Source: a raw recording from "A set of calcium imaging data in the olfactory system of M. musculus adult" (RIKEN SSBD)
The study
In vivo two-photon GCaMP imaging of the adult mouse olfactory system (sensory neurons, their axon terminals in glomeruli, mitral/tufted cells), comparing activity during nasal airflow and during odors at several dilutions.

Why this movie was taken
It is one trial of an odor series, not chosen for what it shows. The mouse is tracheotomized, with artificial sniffing, one cycle per 0.6 s (inferred). The indicator is GCaMP3 in mitral/tufted cells, probably their dendrites in glomeruli (inferred). Odor: para-anisaldehyde 1:100 (dilution inferred from the file name). Stimulus times are not recorded; onset near 55 s is inferred from sampled trials of the series, and the end is unknown. Both panels show the same 509 x 509 µm field. Left: fluorescence (gray). Right: dF/F against the mean of 48-53 s; black no change, red +30%, yellow +80%, white +150% or more, blue -25%, cyan -50%. There are 88 frames, 0.429 s apart (3-frame running mean), from 39.9 to 77.3 s of an 81 s recording. No motion or bleaching correction; detector offset not subtracted. Single sniffs are not resolved; fast flicker or banding may be aliasing.

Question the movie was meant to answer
Does fluorescence in this field change around the odor period, and if so where, when, in which direction and for how long?

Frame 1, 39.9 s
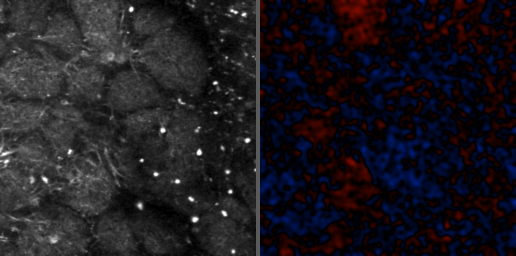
The field is the glomerular layer of the mouse olfactory bulb. The rounded, faintly fluorescent domains, roughly 80-130 µm across, are probably glomeruli filled with the GCaMP3-labelled dendritic tufts of mitral and tufted cells. Fine processes run between and into them, and a small ring-shaped profile at one junction could be a tufted cell body with an indicator-poor nucleus.

From other work, each glomerulus collects axons from sensory neurons expressing one odorant receptor. Their glutamate excites the tufts, calcium enters, and GCaMP3 brightens, while periglomerular and short-axon cells inhibit transmitter release and the tufts themselves. An odor should therefore engage particular glomeruli as units, upward or downward. Because airflow alone can also drive sensory neurons, artificial sniffing supplies a background on which para-anisaldehyde will act, probably from about 55 s.

Now, before the odor, the mitral/tufted population is at its ongoing level. Most of the field differs little from the later 48-53 s reference, but a glomerulus at the upper edge and two patches farther down are modestly higher, and neighbouring neuropil is slightly lower. Since these differences partly follow glomerular outlines, they probably reflect spontaneous or airflow-driven activity, although aliased sniffing or slight focus drift could contribute.

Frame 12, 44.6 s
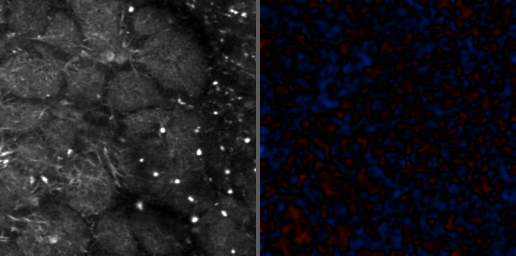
The mitral/tufted network is still at its pre-odor baseline, and its tufts fluctuate by a few percent without building to a sustained response. The fibrous glomerulus low in the field was modestly high at 39.9 s, lower about a second later, weakly high again near 42.9 s and low at 43.8 s. The neuropil beside it tended to do the opposite, and by 44.6 s both are near reference. The upper-edge glomerulus likewise loses its elevation after a partial return, leaving only a faint patch near the lower edge.

Rises in single glomeruli after about 3 s, or five inferred sniffs, could reflect airflow-locked calcium sampled again at a similar sniff phase, but the activity pattern of the field as a whole does not return at that interval. Irregular spontaneous or airflow-driven input is therefore at least as likely. Scan banding alone would not easily give side-by-side neighbours opposite signs, though small tissue movements remain possible. The patches behave like transient background activity.

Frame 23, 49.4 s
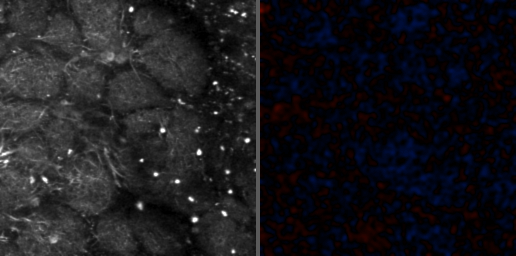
The mitral/tufted network is still in its background state, with neighbouring tufts rising and falling by a few percent at different times and nothing persisting that looks like an odor response. The fibrous glomerulus low in the field dips by 45.5 s, is still low in part at 46.8 s, turns modestly high at 47.6 s and fades within a second. The lower-corner glomerulus beside it falls later, at 46.3 s, and is raised at 48.5 s, while the upper-edge glomerulus is high from about 46.3 to 47.6 s. By 49.4 s only weak patches remain, though this frame lies inside the reference window, which favours small differences.

The pattern still does not repeat after 3 s, which weakens the case for strictly sniff-locked aliasing. Irregular spontaneous input, or airflow drive varying between sniffs, probably contributes. Some rises cross glomerular borders, so focus shifts remain possible. The anatomy is unchanged, and later odor effects must outlast or exceed these fluctuations.

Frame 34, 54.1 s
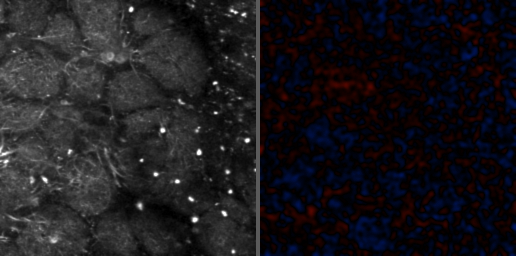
The mitral/tufted network is still in its background state just before the expected odor, with weak rises of a few percent passing among glomeruli and none persisting. The glomerulus in the lower corner beside the fibrous one is modestly high at 50.2 s, low at 51.1 s and partly low until about 52.4 s. The fibrous glomerulus rises at 51.9-52.4 s and is back near reference by 53.2 s. In the upper field, a small glomerulus rises first, then its neighbours across to the upper-edge glomerulus at 52.4-53.2 s. By 54.1 s they have faded, leaving a weak rise mainly in the glomerulus just left of the one below the junction.

Some tufts are instead slightly low at 53.2-54.1 s, including a small mid-field domain and part of the lower-edge glomerulus. These staggered changes fit uneven airflow-driven or spontaneous input, but the band at 54.1 s crosses a glomerular border, so aliased sniffing or tissue motion could contribute. The low patches are too weak to call inhibition.

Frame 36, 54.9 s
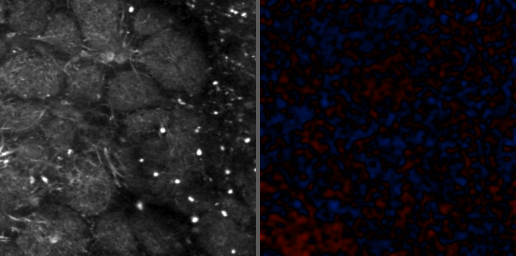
The mitral/tufted tufts in the lower-corner glomerulus gain a little calcium, but the network as a whole is still in its background state. Scattered weak rises along that glomerulus's upper border at 54.1 s become a continuous elevation by 54.5 s, which spreads down through most of it by 54.9 s. The fibrous glomerulus above does not join in, so the rise respects a glomerular unit, as shared receptor input would predict.

The gain is only about 4%, no larger than the same glomerulus's passing rises near 44 and 48.5 s, so another airflow-driven or spontaneous fluctuation is the simplest reading. It falls near the inferred onset, and the running mean mixes in slightly later signal, so a first trace of odor-driven excitation is possible but not shown.

Elsewhere, the weak rise in the glomerulus left of the one below the junction fades. The lower-edge and small mid-field domains lose their lows, which supports treating those as fluctuation rather than inhibition.

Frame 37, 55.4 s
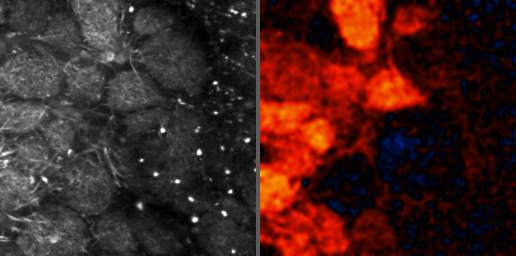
Para-anisaldehyde is now very probably driving the mitral/tufted network: within one frame, calcium rises together in many glomeruli, well beyond any earlier fluctuation. The tufts of the upper-edge glomerulus, the one below the junction, the small mid-field domain and several along the left side reach roughly +40-50%. Because the running mean dilutes a sudden rise, the true jump is probably steeper.

The response largely follows glomerular borders while the anatomy stays in place, which argues against a focus shift. It fits shared receptor input to each glomerulus, and a 1:100 odor could recruit many receptor types. The large glomerulus right of the junction and the fibrous one stay near reference, so the drive is selective.

The lower-corner glomerulus jumps to about +24% in the same frame as the others, far above its weak rise at 54.9 s, so that rise need not have been an early odor response. Tufts below and beside the junction's lower glomerulus dip slightly, but within background range, so this is more likely ongoing fluctuation than inhibition.

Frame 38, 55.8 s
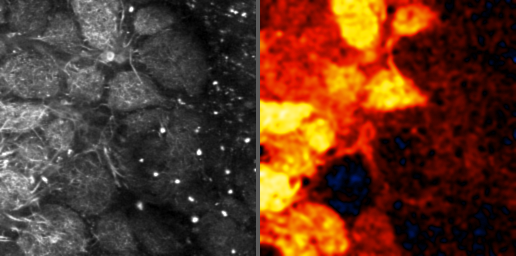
The mitral/tufted response to para-anisaldehyde is building to a large rise within a sniff or two: the tufts of the most active glomeruli reach about +75-100%. They have gained roughly equal amounts in this frame and the last, as expected if one abrupt jump is spread over a three-frame average, so the apparent climb mostly reflects the averaging. The left-side glomeruli lead, so strength is graded, probably by receptor affinity and bulbar inhibition. The glomerulus left of the upper-edge one starts to rise only now, one frame after its neighbours. Weaker, diffuse rises around active units may include out-of-focus light.

Calcium also rises outside the tufts. The ring-shaped cell at the junction brightens, as does a thin process reaching the glomerulus below it, consistent with a tufted cell and a dendrite being excited, though their connection is not resolved.

The fibrous glomerulus appears as a compact core among active neighbours, at most 2% below reference. Reduced input or inhibition is plausible, but the dip is within background range. The low patch below the junction's lower glomerulus has mostly gone.

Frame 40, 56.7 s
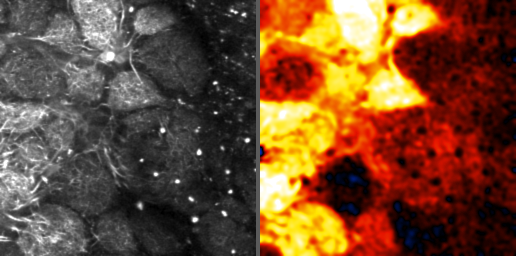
The mitral/tufted response to para-anisaldehyde has finished its jump, and glomeruli already diverge. Tufts in the upper-edge glomerulus, the one below the junction and the lower left bright one reach about +125-140% and level off after 56.2 s. The glomerulus left of the upper-edge one lags by about one frame and is still climbing, near +90%, perhaps through weaker or slower receptor drive.

Other units fade while these hold. The small mid-field domain drops from about +100% at 56.2 s to +78%, and the left-side glomerulus just below the large left one begins to fall. The large left glomerulus loses about half of its +33% rise, and the large one right of the junction passes a brief, weak peak near +14%. Adaptation of sensory input or inhibition from periglomerular or short-axon circuits could cut excitation short, although the weaker rises may have included light from neighbours.

The dim tissue right of the fibrous glomerulus gains about 14%, while bright bodies within it barely change, which argues against a general brightness shift. The ring-shaped cell brightens further, supporting its excitation. The fibrous glomerulus is back near reference, so its inhibition remains unproven.

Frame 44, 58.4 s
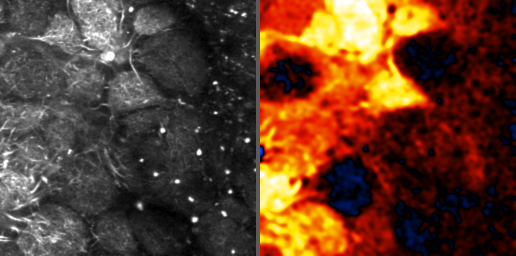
The mitral/tufted response to para-anisaldehyde has passed its peak in many glomeruli and is separating into sustained, decaying and weakly suppressed units. Tufts in the upper-edge glomerulus stay near their maximum and its late-joining neighbour levels off near +110%. The left-side glomerulus below the large left one falls from about +120% to +50%, mostly by 57.5 s, the small mid-field domain loses about half, and the glomerulus below the junction fades more slowly. Such unequal decay argues against simple odor washout; receptor adaptation or recruited inhibition could differ between glomeruli.

Suppression appears. The fibrous glomerulus drops across most of its area by 57.5 s and stays about 4-5% low, despite any light spilling in from neighbours. Lateral inhibition could lower its ongoing drive, but so could loss of sensory input: in other work, falls in mitral/tufted calcium were nearly always matched by falls in glutamate (PMC8059884). The glomerulus right of the junction loses its brief rise and sits at or just below reference, as do patches in the large left one's core.

The dim tissue right of the fibrous glomerulus largely loses its rise, but fine processes along that border stay elevated, probably dendrites of excited cells.

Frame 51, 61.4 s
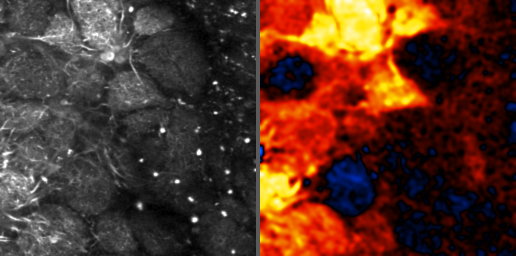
The mitral/tufted network is settling into a slowly declining response, with excitation fading at different rates while suppression holds. Tufts in the upper-edge glomerulus fall from about +130% to +105%, and the lower left bright one also remains strong. The glomerulus below the junction fades steadily, and the lower-corner one drops to about half its peak. The ring-shaped cell dims moderately, so calcium probably falls in the soma as well as in tufts; its pale centre was hidden at the peak partly because the image saturates there.

The fibrous glomerulus deepens mainly by 59.2-59.7 s and then holds about 6-8% below reference, while the large left one's core stays within a few percent of reference, patchily low. Suppression that persists as nearby excitation wanes fits maintained inhibition or maintained loss of sensory drive, though less stray light from fading neighbours could exaggerate it. The glomerulus right of the junction differs: its weak dip is clearest near 59.2-59.7 s and then partly recovers. The processes bordering the fibrous glomerulus largely lose their rise by 59.7 s, and the dim tissue beside it loses the rest of its rise, with scattered patches slightly below baseline.

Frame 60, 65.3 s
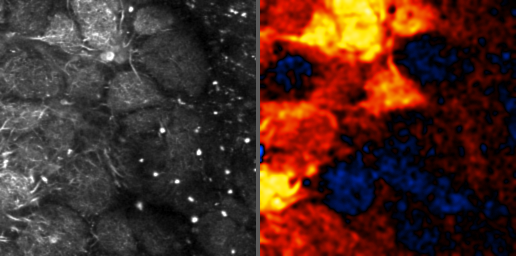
The mitral/tufted network is in a slow, unequal decline: excitation weakens while low activity spreads to more tissue. Tufts in the upper-edge glomerulus ease to about +85%, and the lower left bright one falls only slightly, also to about +85%. The glomerulus below the junction drops to about +50%, and the lower-corner one loses half of what remained, reaching roughly +20%, whereas the left-side glomerulus below the large left one holds near +40%. GCaMP3 fluorescence decays at about 1-5 per second (PMC4630588), so the remaining signal probably reflects continuing calcium entry from persistent odor input or circuit activity.

The glomerulus right of the junction becomes more continuously low from about 62.7 s, by about 2-4%. In the dim tissue right of the fibrous glomerulus, scattered lows merge into a weak band by about 64 s, possibly through spreading inhibition, bleaching or fading stray light. The fibrous glomerulus itself stays 6-9% low without a steady trend, which makes bleaching or stray-light loss less likely as its main cause and favours maintained suppression.

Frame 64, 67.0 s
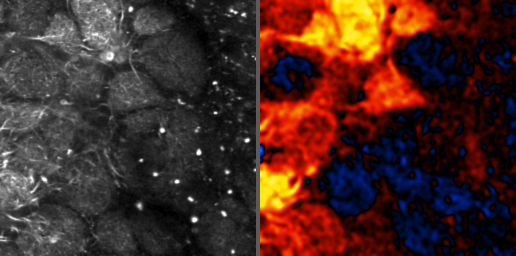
The mitral/tufted network keeps its mixed state of excitation and suppression, with little change. In the small mid-field domain, the core tufts stay near +20%, fading slightly in places, while a curved strip along the border facing the dim tissue holds near +30%. The strip was already the brighter of the two, and it continues from fine processes that leave the tip of the neighbouring left-side glomerulus. It therefore probably contains dendrites of that glomerulus's cells, rather than tufts of the domain controlled separately. The rise in the core could also be partly light from above or below the focal plane.

Elsewhere, the glomerulus below the junction fades further, to about +40%, whereas the upper-edge and lower left bright ones ease only slightly, so there is no field-wide collapse to suggest the odor has ended. The fibrous glomerulus is shallower at 65.7 s, deeper at 66.1-66.6 s and shallower again by 67.0 s, between about -5% and -9%. Its suppression is therefore maintained but fluctuating.

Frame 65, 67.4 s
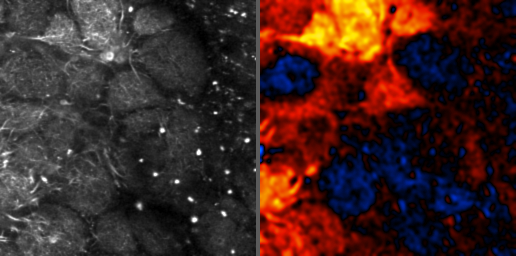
Mitral/tufted excitation is now falling in several glomeruli at once, the first abrupt, shared decline since the response began. The lower left bright glomerulus, which had been declining slowly, drops from about +75% to +45% in one frame, and the running mean makes the true fall steeper. The one below the junction loses a third of its rise, the left-side glomerulus below the large left one about half, and the small mid-field domain's core nears reference while the border strip dims less. The upper-edge glomerulus loses only about a tenth and its late-joining neighbour holds, which argues against a general brightness shift.

This could be the start of odor withdrawal, or an unusually weak sniff; continued decline would favour the first. The upper glomeruli may lag only because they are scanned at a different moment within each frame, so slower decay of strongly driven tufts need not be assumed.

Low activity in the large left glomerulus spreads from a broken ring to most of its area, now about 7% below reference. Inhibition may be outlasting a fading excitatory drive, although less stray light from dimming neighbours could also expose it. The fibrous glomerulus stays low with little change, so suppression there has not lifted along with the excitation.

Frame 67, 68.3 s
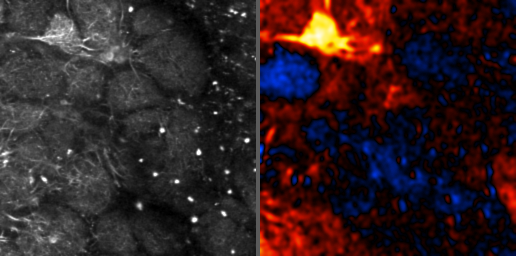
Para-anisaldehyde drive is very probably ending. The lower left bright glomerulus and the small one right of the upper-edge glomerulus fall almost to baseline, and the one below the junction loses about two thirds of its rise. The upper-edge glomerulus falls mainly after 67.8 s, to about +20%, and the ring-shaped cell dims too.

The late-joining neighbour does the opposite, climbing from about +70% to +115%, and the processes running from it also brighten. A glomerulus cut by the field's right edge, low in the field, likewise rises from near reference to about +25%. Release from inhibition by the collapsing glomeruli could explain these rises, but odor-off responses in their sensory input are equally possible. The late-joining unit was excited throughout the odor, so this is added excitation rather than rebound from a suppressed state.

Suppression also divides: the fibrous glomerulus recovers most of the way to baseline after 67.8 s, while the large left one becomes low throughout, about 13% below reference, and the small mid-field domain's core slips below reference. These opposite changes argue against a general brightness shift and suggest separate inhibitory or sensory timing, or unmasking as neighbouring light fades.

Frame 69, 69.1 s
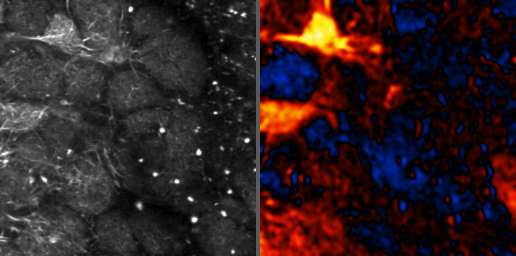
The mitral/tufted network is producing another delayed excitation as the odor drive fades. Tufts in the left-side glomerulus just below the large left one were among the strongest at odor onset and had fallen to about +10% at 68.3 s; they climb again through 68.7 s to about +50%, and processes leaving the lower border and tip brighten too, probably dendrites of the same cells. The late-joining neighbour of the upper-edge glomerulus eases slightly to about +100%, and the right-edge glomerulus stays near its new high, while most odor-excited tufts keep losing calcium. Odor-off input from sensory neurons or release from inhibition could cause these rises; disinhibition alone need not explain their different timing.

The large left glomerulus lies between two of these units yet stays low, only slightly shallower, so fading neighbour light is unlikely to be the main cause; active inhibition or lost sensory drive fits better. Elsewhere, the glomerulus right of the junction recovers about half of its dip and the fibrous one moves slightly above reference, while the small one right of the upper-edge glomerulus slips about 7% below it, so recovery remains glomerulus-specific.

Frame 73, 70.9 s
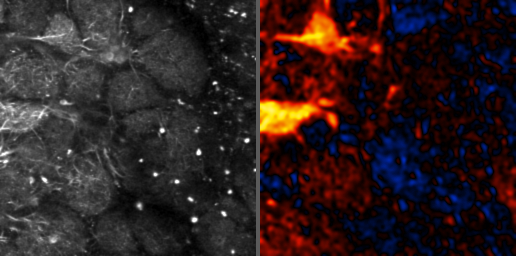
The delayed excitation is now moving apart in time between its units. Tufts in the glomerulus just below the large left one keep gaining calcium, to nearly +80%, levelling off after 70.4 s. A small oval profile and the curved strip at its tip brighten in parallel, to about +50%, probably a cell body or dendrites of the same mitral/tufted cells. The upper late-joining glomerulus instead declines steadily, from about +97% to +62%, and the right-edge glomerulus falls by about half after 69.6 s. Separate odor-off inputs or releases from inhibition fit this better than one shared release.

The large left glomerulus loses its suppression, breaking into patches at 70.0 s and slightly passing reference by 70.4 s. Inhibition there is probably lifting or sensory drive returning, so high activity in the two neighbours is not enough to maintain it. Stray light may help, but the small domain beneath the rising tip stays slightly low.

The fibrous glomerulus, suppressed during the odor, is now about 7-10% above baseline, beyond its pre-odor fluctuations, while the dim tissue beside it remains low, so their suppression has separated.

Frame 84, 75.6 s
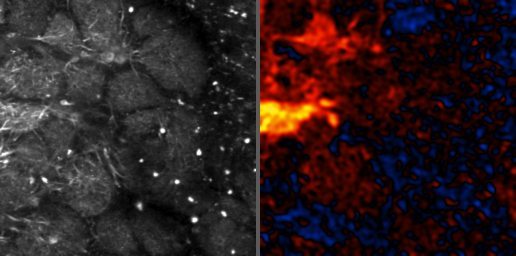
The mitral/tufted network is mostly settling back, but one delayed unit stays excited and two formerly suppressed ones overshoot. Tufts in the glomerulus just below the large left one hold near +70%, with the profiles at its tip staying bright alongside, while the late-joining upper one declines gradually to about +28%. GCaMP3 decays much faster than this plateau, so calcium entry probably continues. A brief post-inhibitory rebound fits poorly, since this unit was not suppressed before; prolonged odor-off input or residual, diluted odor acting once inhibition has weakened fits better.

Suppression has given way to mild excitation elsewhere. The fibrous glomerulus climbs to about +14-17% near 71.7 and 73.4 s, several times its pre-odor fluctuations, before easing, and the large left glomerulus holds a modest rise of about 12%. Release from inhibition or returning sensory drive could carry both past baseline. The small domain beneath the tip passes from low to weakly high by 73.4 s, and the low in the dim tissue shrinks into patches. Recovery is incomplete, since the small glomerulus right of the upper-edge one stays low and the lower-corner one dips partly below reference by 75.6 s.

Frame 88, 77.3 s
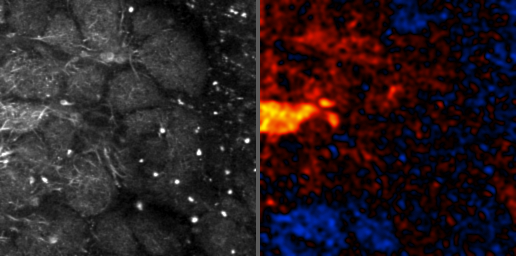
The mitral/tufted network is close to background, but one delayed unit remains active while some previously excited tufts undershoot. Tufts in the glomerulus just below the large left one stay near +60-70%, easing only slightly more than 8 s after they began to rise, so prolonged sensory input or residual odor still fits better than brief rebound. The late-joining upper glomerulus keeps fading, to about +16%.

The lower-corner glomerulus, once odor-excited, sinks about 8% below reference across most of its area, and part of the lower-edge one follows. Sensory neurons left adapted by the odor may now give weaker airflow drive, or inhibition may linger. Bleaching alone is unlikely, since the dim tissue beside the fibrous glomerulus loses most of its low over the same period.

The fibrous glomerulus is still about 9% high at 76.0-76.4 s but near reference by 77.3 s, so its overshoot is ending. The movie ends before every glomerulus has recovered.

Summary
Each glomerulus gathers input from sensory neurons expressing one odorant receptor and passes it to mitral/tufted tufts, while local interneurons adjust the output. Here GCaMP3 probably reports calcium in those tufts. From 39.9 to 54.9 s the tufts showed only weak, passing fluctuations of a few percent, probably airflow-driven or spontaneous. At 55.4 s many glomeruli jumped together, several reaching about +125-140% by 56.7 s. Some then lost half their rise within about two seconds, others declined slowly over ten, and the fibrous glomerulus stayed 6-9% below baseline. Most excitation collapsed at 67.4-68.3 s, suggesting odor withdrawal. Three glomeruli then gained calcium: the late-joining upper one and one at the right edge by 68.3 s, and the one below the large left glomerulus from 68.7 s, still high at 77.3 s. The large left glomerulus dipped about 13% at 68.3 s; it and the fibrous one later overshot baseline, while the lower-corner one ended below it.

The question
Yes: fluorescence changes strongly, in both directions and glomerulus by glomerulus. Increases begin at 55.4 s, peak around 56-58 s in many glomeruli and mostly collapse by 68.3 s, about 13 s after onset. The fibrous glomerulus is low from about 57.5 to 68 s; the large left one, briefly excited and then near reference, is clearly low only from 67.4 to 70 s. Later increases extend to the movie's end. Frames at 55.4, 56.7, 61.4, 68.3 and 77.3 s show this, and two repeat trials of the same field show the same jump, collapse and delayed rises at nearly the same times, so these are tied to the stimulus. The movie answers where, when and direction clearly, but cause only partly: stimulus times are unrecorded, some signals outlast the movie, there is no odor-free control, and uncorrected offset, bleaching and stray light make amplitudes approximate. The three-frame mean and the scan order limit timing to about one frame.

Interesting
1. Three glomeruli gained calcium as others collapsed; one lasted over 8 s. Two of them were already strongly excited at odor onset, so simple rebound from suppression does not fit. Other work finds largely separate glomerular ensembles during and after odor (PMC13066794). Odor-off sensory input, residual diluted odor or disinhibition could explain this. I am confident of the timing, unsure of the cause. Imaging sensory terminals alongside tufts, with recorded valve times and varied odor duration and dilution, would separate these.

2. The fibrous glomerulus was suppressed during odor and overshot to about +17% afterwards; the large left one dipped only as the odor ended, recovered about 2 s later and overshot too. Lateral inhibition is one explanation, but in other work calcium suppression in mitral/tufted cells usually came with reduced glutamate (PMC8059884). Suppression and overshoot are fairly certain, their mechanism not. Imaging glutamate, with airflow stopped or GABA receptors blocked locally, would test it.

3. Glomeruli that jumped together diverged within two seconds: the upper-edge and lower left ones stayed high, whereas the one below the large left glomerulus and the small mid-field domain fell by half. Receptor adaptation or inhibition within the glomerulus could do this. The divergence recurs in the repeats, though the small domain's fall is slower in one; the cause is open. Comparing sensory terminals with tufts would distinguish them.

